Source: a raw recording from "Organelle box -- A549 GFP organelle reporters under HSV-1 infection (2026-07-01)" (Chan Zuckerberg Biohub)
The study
Live human A549 lung adenocarcinoma cells, each well carrying one GFP-tagged organelle marker (NPM1, H2BC21, SLC3A2, ACTB, G3BP1 or CLTA), were left uninfected or given mCherry-tagged herpes simplex virus 1 (HSV-1) at MOI 3, and imaged on a spinning-disk confocal.

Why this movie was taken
It is one of 16 fields of the infected CLTA well, B6; nine fields of well A6 are the uninfected control. Fields of one well may overlap and are not independent replicates. It was not selected for any event. Top left: GFP-CLTA, marking clathrin-coated vesicles, a maximum projection that may not span the cells' whole depth. Top right: label-free phase, one plane. Bottom left: viral mCherry, which fills infected cells, one plane. Bottom right: Hoechst (DNA), one plane. Seven frames, at 0, 3, 6, 9, 12, 15 and 18 h after virus was added; 0.351 µm per pixel. Cells can move, divide or detach unseen between frames. Fluorescence is reduced in size, with gamma 0.7 and fixed contrast; the brightest parts can saturate. Bleaching, drift and focus are uncorrected.

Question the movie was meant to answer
What, if anything, happens to the GFP-CLTA pattern, cell shape, nuclei and viral mCherry signal over 18 h after HSV-1 is added, and does it differ between cells?

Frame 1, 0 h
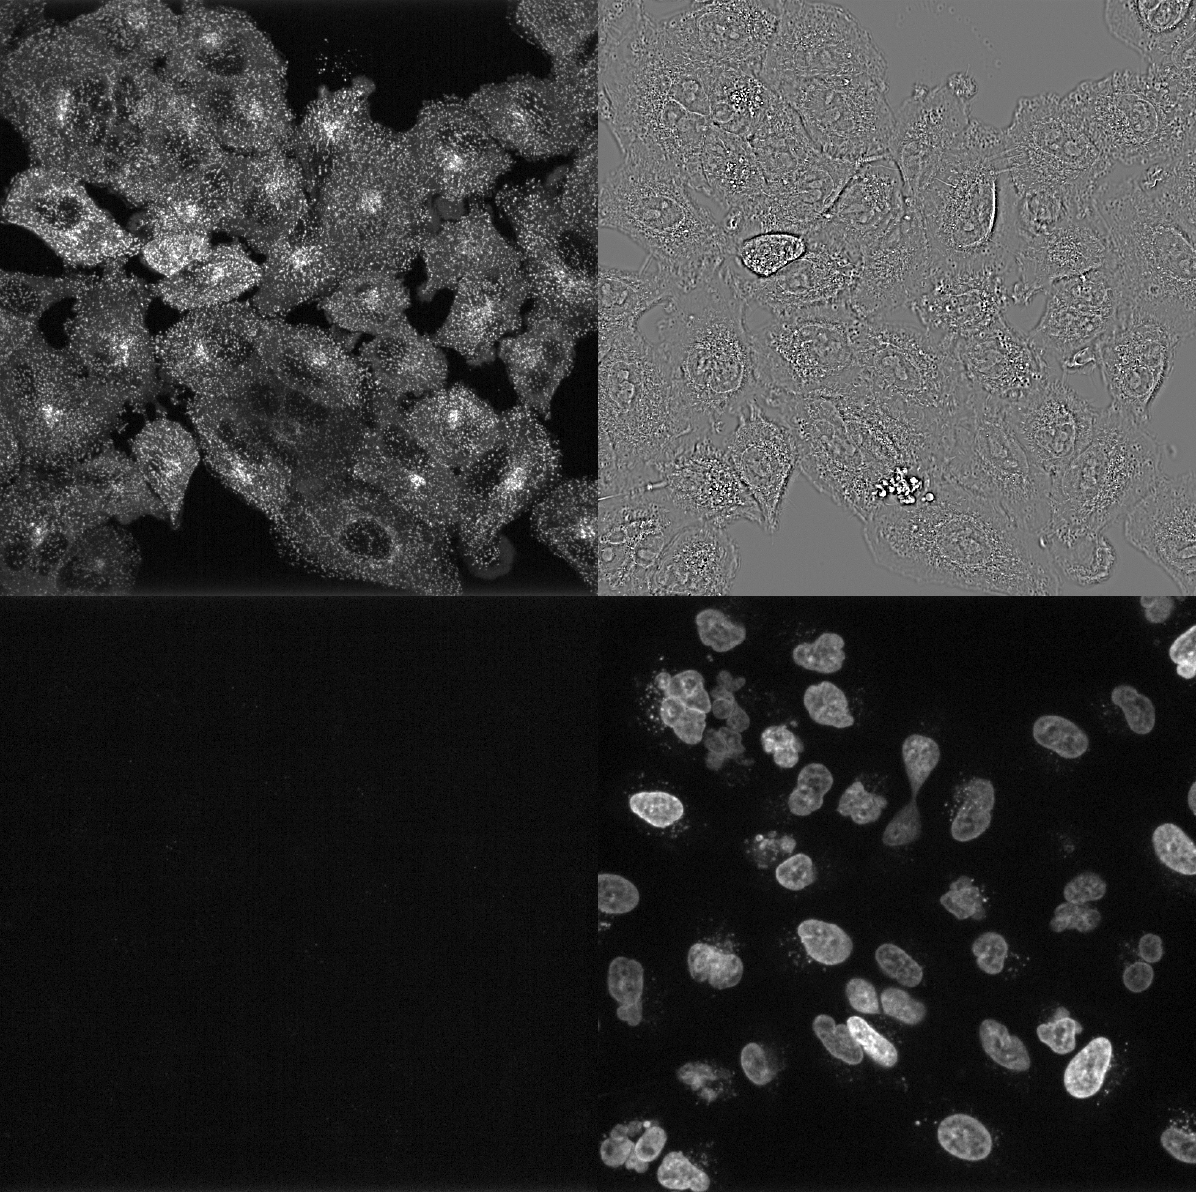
These A549 epithelial cells carry GFP on clathrin light chain A, a subunit of the three-legged triskelions that assemble into coats. Coats at the plasma membrane bud off endocytic vesicles, while those on the trans-Golgi network (TGN) and endosomes sort cargo. Both pools are probably present here: puncta are scattered across each cell, and in many cells a dense cluster sits beside the nucleus, where the TGN and recycling endosomes usually gather.

HSV-1 is known to enter by membrane fusion or after endocytosis, send its capsid along microtubules to the nucleus, replicate its DNA there, and acquire its final envelope on TGN- or endosome-derived membranes. The experiment therefore asks whether infection disturbs clathrin organisation, and whether cells differ.

At 0 h no cell shows viral mCherry above background, as expected before viral genes have been expressed. Most cells are flat and spread in a patchy sheet, though one is compact and strongly refractile. Nuclei already vary: some are smooth ovals, but many are lobed or broken into several bodies, and two are joined by a thin DNA strand, probably a chromatin bridge left from faulty division. These defects precede any plausible viral effect, so later nuclear changes must be judged against this baseline.

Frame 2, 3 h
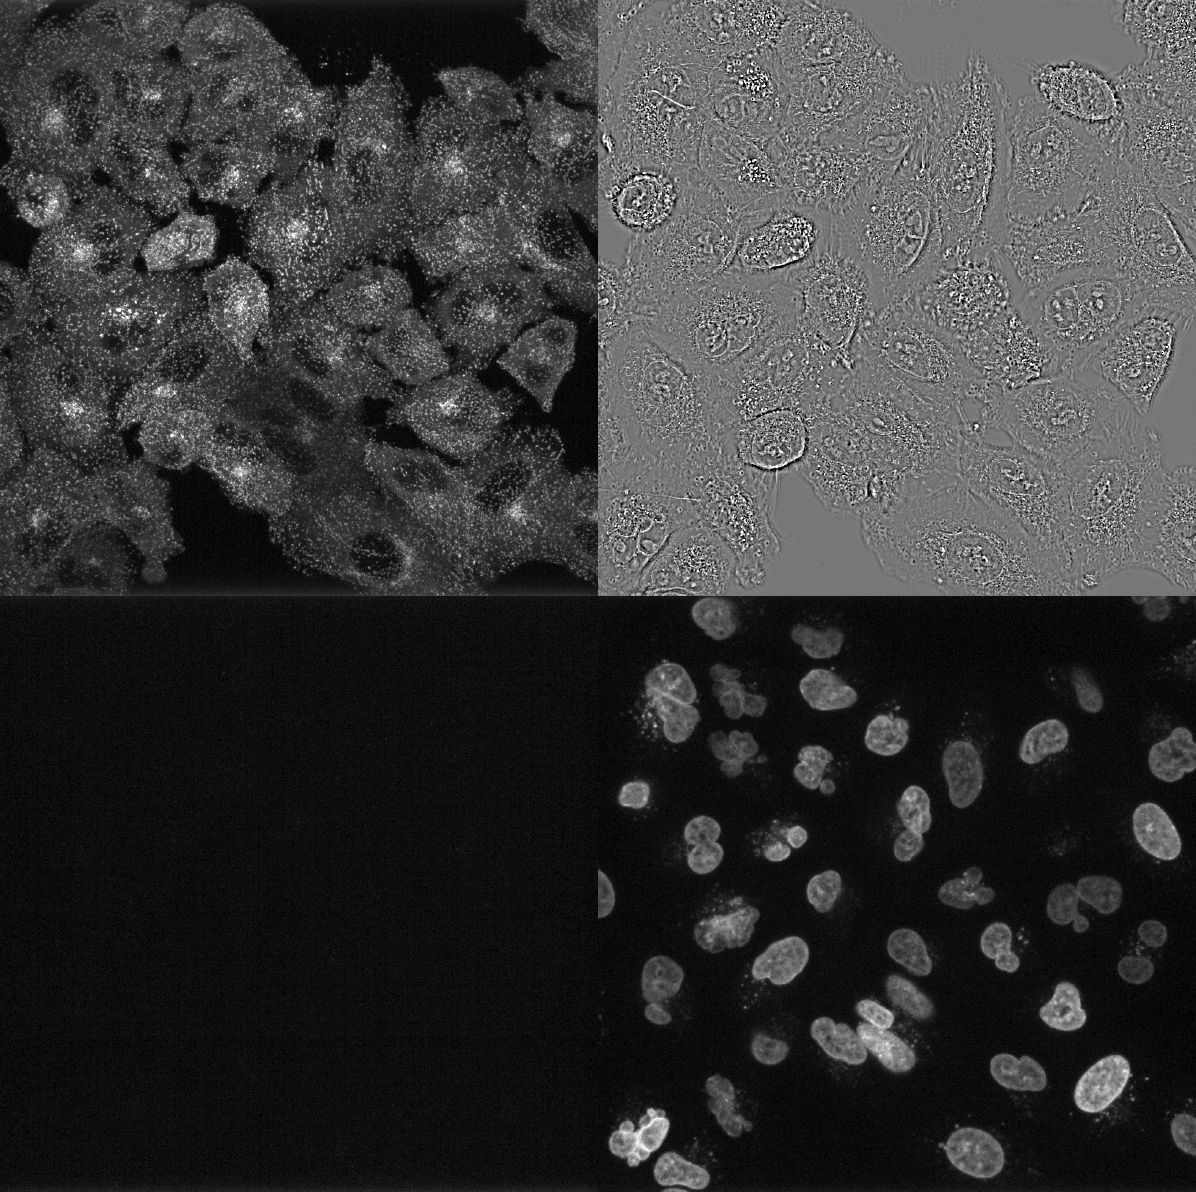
The cells show no detectable viral reporter at 3 h, with mCherry still at background everywhere. This does not mean entry has failed: in other cell types HSV-1 capsids reach the nucleus and start immediate-early transcription within a few hours, while a visible signal also needs enough reporter to be made and mature.

Clathrin organisation is broadly intact, with scattered puncta and juxtanuclear clusters persisting in most cells, so neither coat pool has visibly collapsed. Cells have crawled and changed shape, closing some gaps in the sheet and opening others.

A few more cells are now compact and refractile. One near the left edge, probably the spread, clathrin-bright cell seen there earlier, has rounded up around a smaller nucleus. Stress, early death, detachment or an early viral effect could explain this; without mCherry, infection cannot be assigned. Lobed nuclei remain common, as at baseline. The chromatin bridge is no longer evident, though whether it broke or retracted was missed between frames.

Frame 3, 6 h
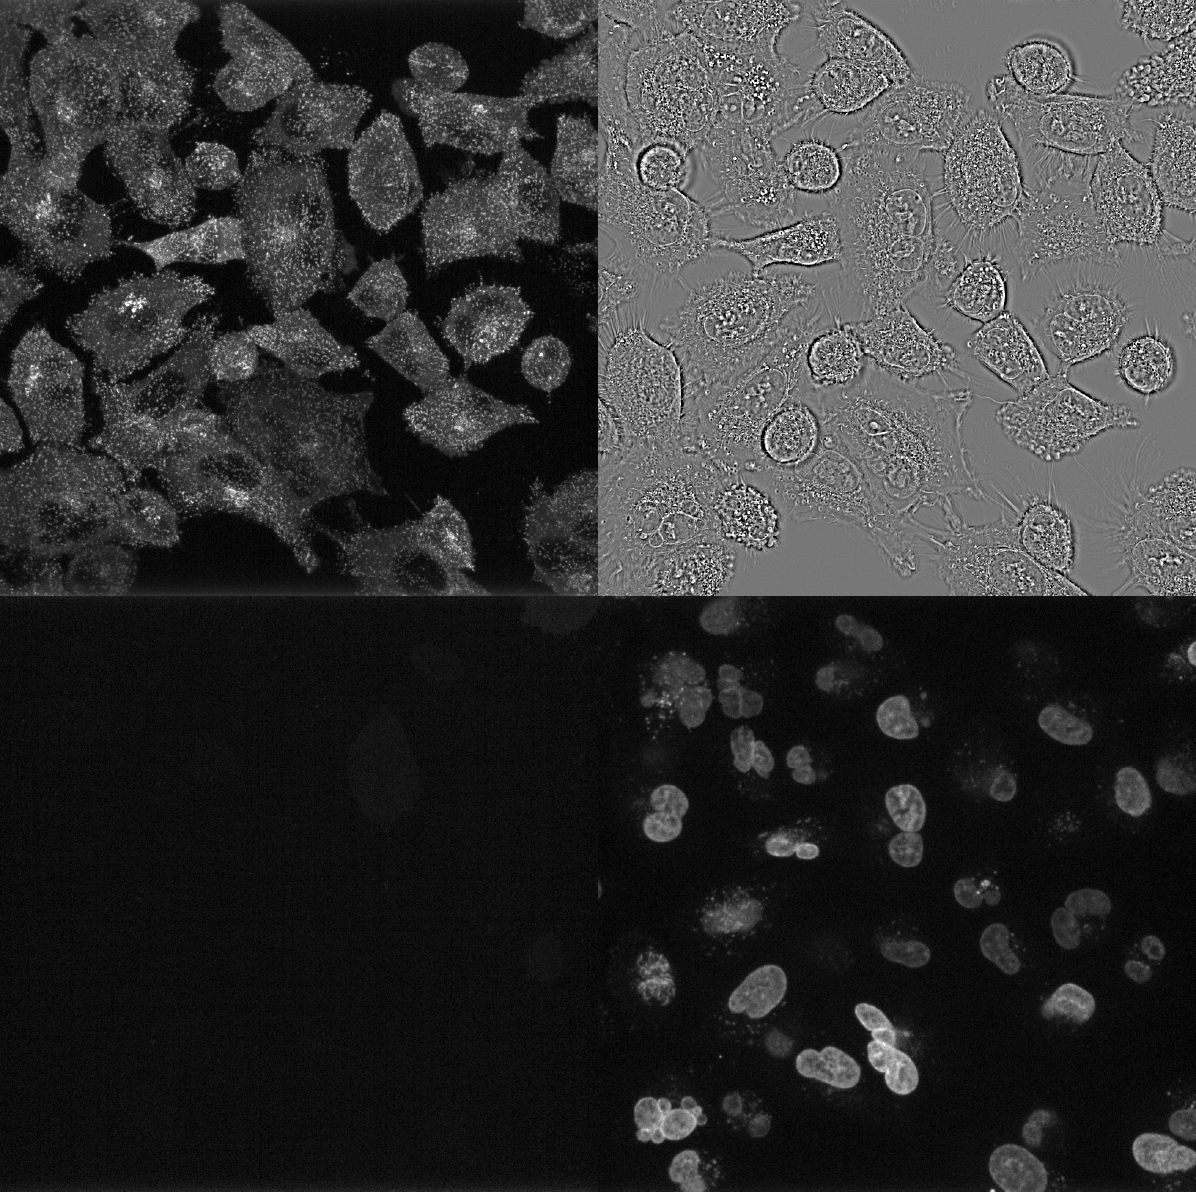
The cells are losing their spread, sheet-like organisation. Many have retracted or rounded, opening wide gaps and leaving thin retraction fibres where the shrinking margin is still anchored; cell cover falls from about 87% of the field to 71%. Three uninfected fields gain cover over the same interval, so virus exposure is a likelier driver than imaging or culture alone. Wild-type HSV-1 rounds other cells, even though its pUL7-pUL51 complex helps stabilise focal adhesions (PMC5215335).

Viral mCherry is just emerging in a few cells, most clearly a spindle-shaped cell in the upper centre, one at the upper-right corner and a small compact cell at the right. Most retracted cells remain at background, so retraction usually precedes detectable reporter.

Clathrin puncta persist, so coats have not broadly disassembled, but distinct juxtanuclear clusters drop from about 27 to 16. The spindle-shaped cell lacks one, while several spread cells keep theirs. TGN or endosome dispersal is possible; rounding could also redistribute them in projection.

A reporter-negative cell near the left edge has condensed its chromatin into threads in two adjacent masses, probably entering mitosis. Other nuclei look dim or grainy, partly perhaps because rounding lifts them from the Hoechst plane. One compact cell from 3 h has elongated, so compaction is not always terminal.

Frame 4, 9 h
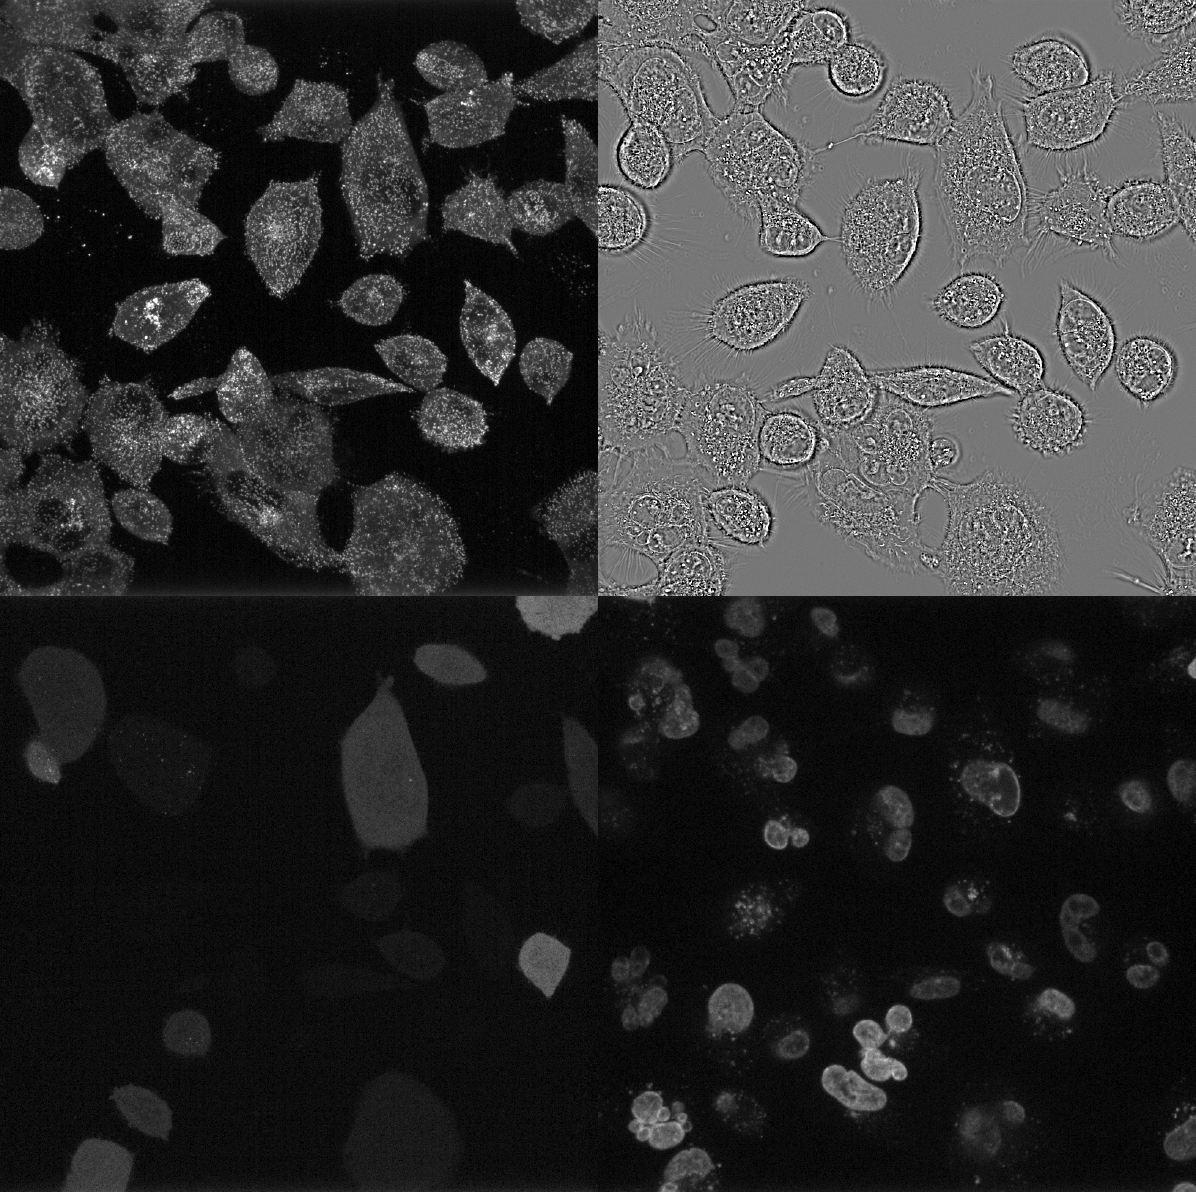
The virus is now expressing its genes in many cells, but unevenly: about a third of the cell-covered area is above background. mCherry ranges from strong in a few cells, such as the upper-right-corner cell and a small kite-shaped cell on the right that was barely detectable at 6 h, through faint in many to background in others. Different numbers of genomes starting expression, or different start times, probably explain this spread; few incoming HSV-1 genomes start expression in any one cell (PMC5138200).

Cell retraction and reporter remain poorly matched. Two formerly broad cells have shrunk to compact shapes while still at background, whereas the reporter-positive spindle cell has lengthened and spread.

Distinct clathrin clusters have halved again, from about 16 to 8. The spindle cell has only scattered puncta and several background cells keep clusters, suggesting TGN or endosome dispersal with expression, but one small positive cell at the left also has a bright cluster, so the link is not strict.

One lobe of the spindle cell's nucleus now has a bright rim and dark interior. Growing viral replication compartments are known to push chromatin outward (PMC6832731), but the lobed shape and a single focal plane leave this uncertain. The left-edge cell with thread-like chromatin at 6 h now has several small nuclei in one broad body, probably a division that failed to separate.

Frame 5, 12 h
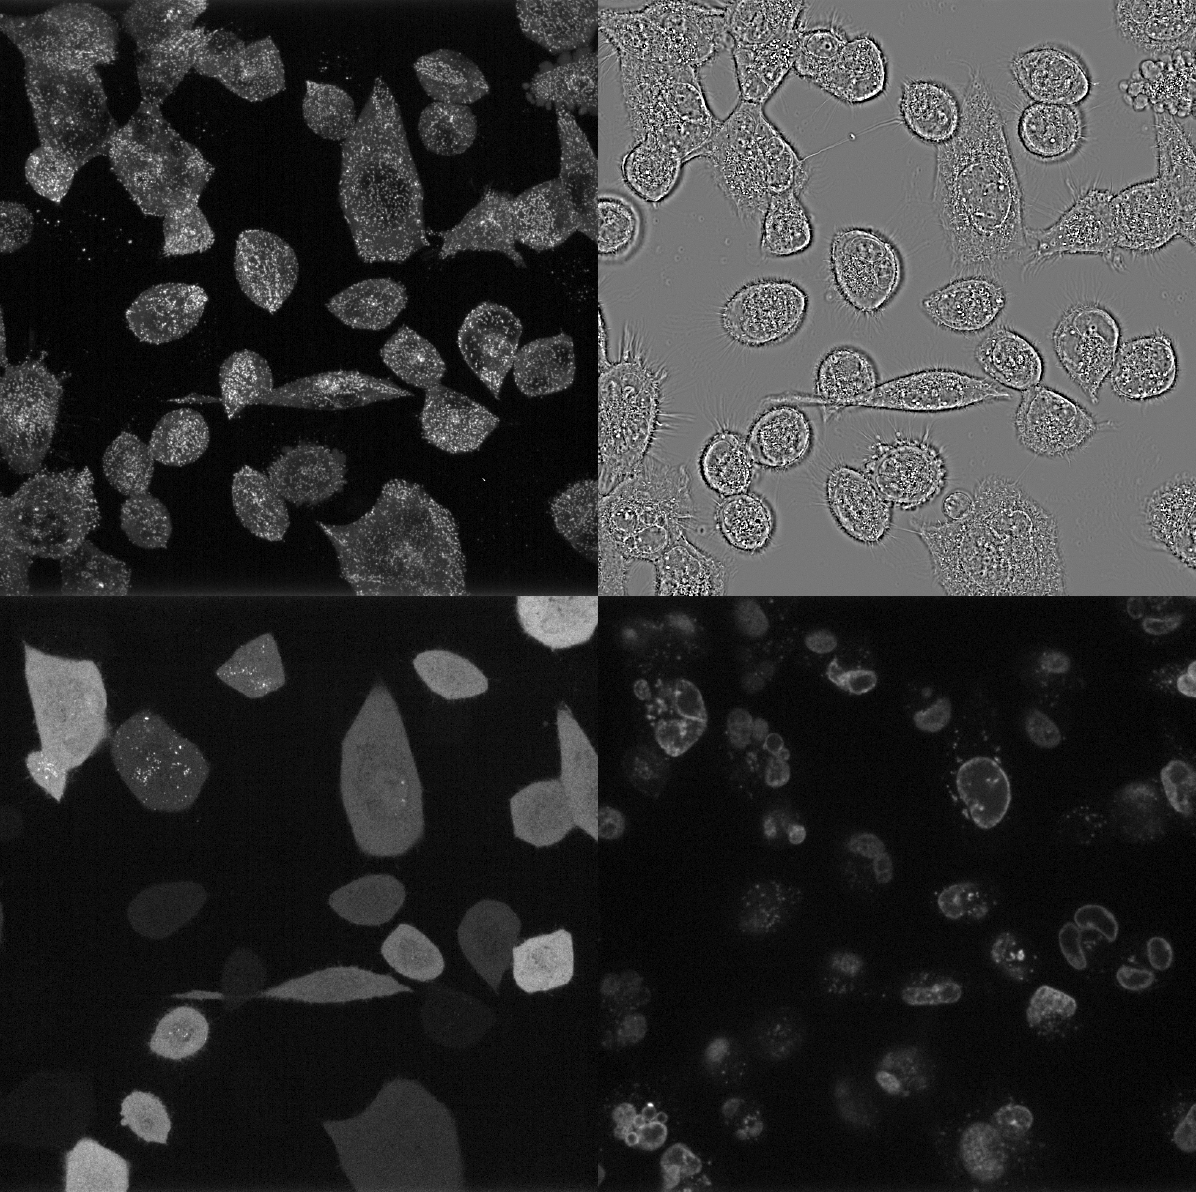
Viral gene expression has climbed steeply in many cells, and about two thirds of the cell-covered area is now mCherry-positive. The broad upper-left cell and the slender central one, both faint at 9 h, are now bright, rising roughly eightfold or more, whereas the large spindle cell only doubles. Several upper-left cells also hold mCherry puncta, perhaps reporter collecting in lysosomes or aggregates.

The spindle cell's nucleus is now a large, smooth oval with a bright DNA rim and dark interior. Rimmed nuclei also appear in the teardrop and bright kite-shaped cells at right. In other cells, replication compartments enlarge about tenfold between 6 and 11.5 h as chromatin moves to the nuclear edge (PMC6832731), which strengthens that reading, although focus still matters.

The left-centre cell with a bright clathrin cluster at 9 h now has mostly scattered puncta as its reporter faintly appears. This fits TGN or endosome dispersal; the cell was already compact while it kept its cluster, so rounding alone is a weaker explanation.

Much of the lower sheet has retracted into compact cells, several still at background. An upper-right cell, also at background, is covered in large blebs. It was blebbed at 6 h and smooth at 9 h, so bursts of contractile blebbing fit better than steady apoptosis. Visible reporter does not predict cell shape.

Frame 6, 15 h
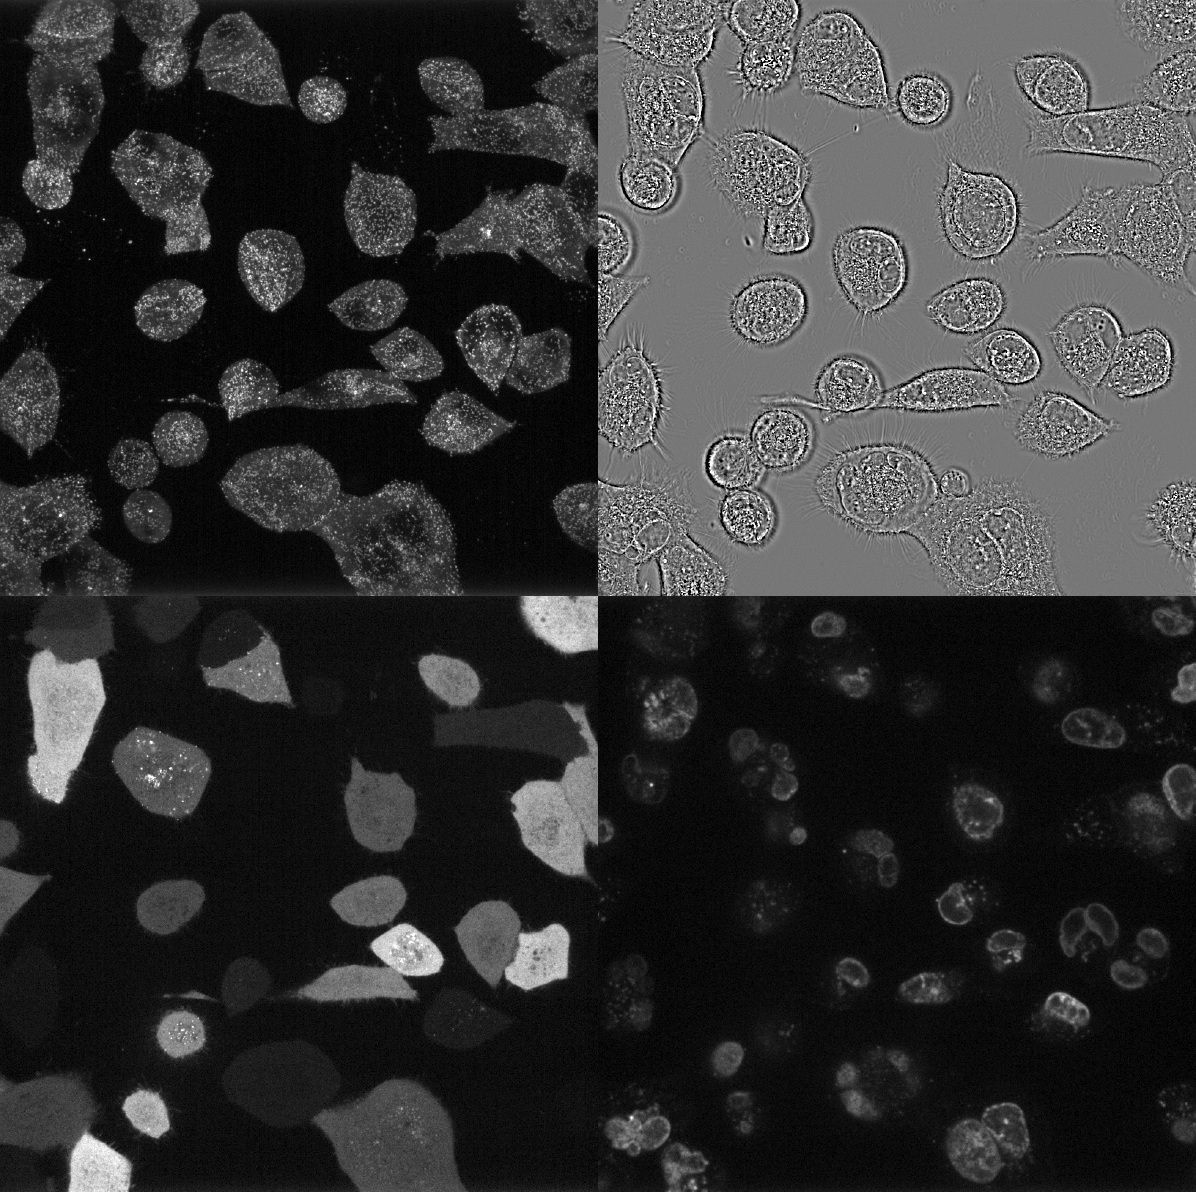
Viral expression keeps spreading and intensifying, with mCherry now above background over about 85% of the cell-covered area. The teardrop cell triples, the oval left-centre and a lower-left cell become clearly positive, and a small cell beside the slender one has become very bright, with concentrated central mCherry. The bright kite-shaped cell now contains reporter-free holes, perhaps vacuoles.

The large spindle cell retracts abruptly to about half its area, leaving fibres and clathrin puncta where its tip had been, while its mCherry stays level. Its remaining clathrin is scattered puncta, and its rimmed nucleus has shrunk and become lumpier. More positive cells near the teardrop now have rimmed nuclei, consistent with chromatin displacement.

Shape changes remain reversible. The upper-right blebbing cell has smoothed again, recognisable by its bright, lobed nucleus and still at background, so it was not dying. Below it, a cell, probably one that was round at 12 h, has spread long and become faintly positive. A compact, spiky lower cell has also broadened as faint reporter appears; its oval neighbour is no longer separate, and may have detached, moved beneath it or fused with it.

Clathrin clusters are now few. A right-hand background cell keeps one, whereas the newly positive lower-left cell has only a few enlarged bright spots, its 9 h cluster gone.

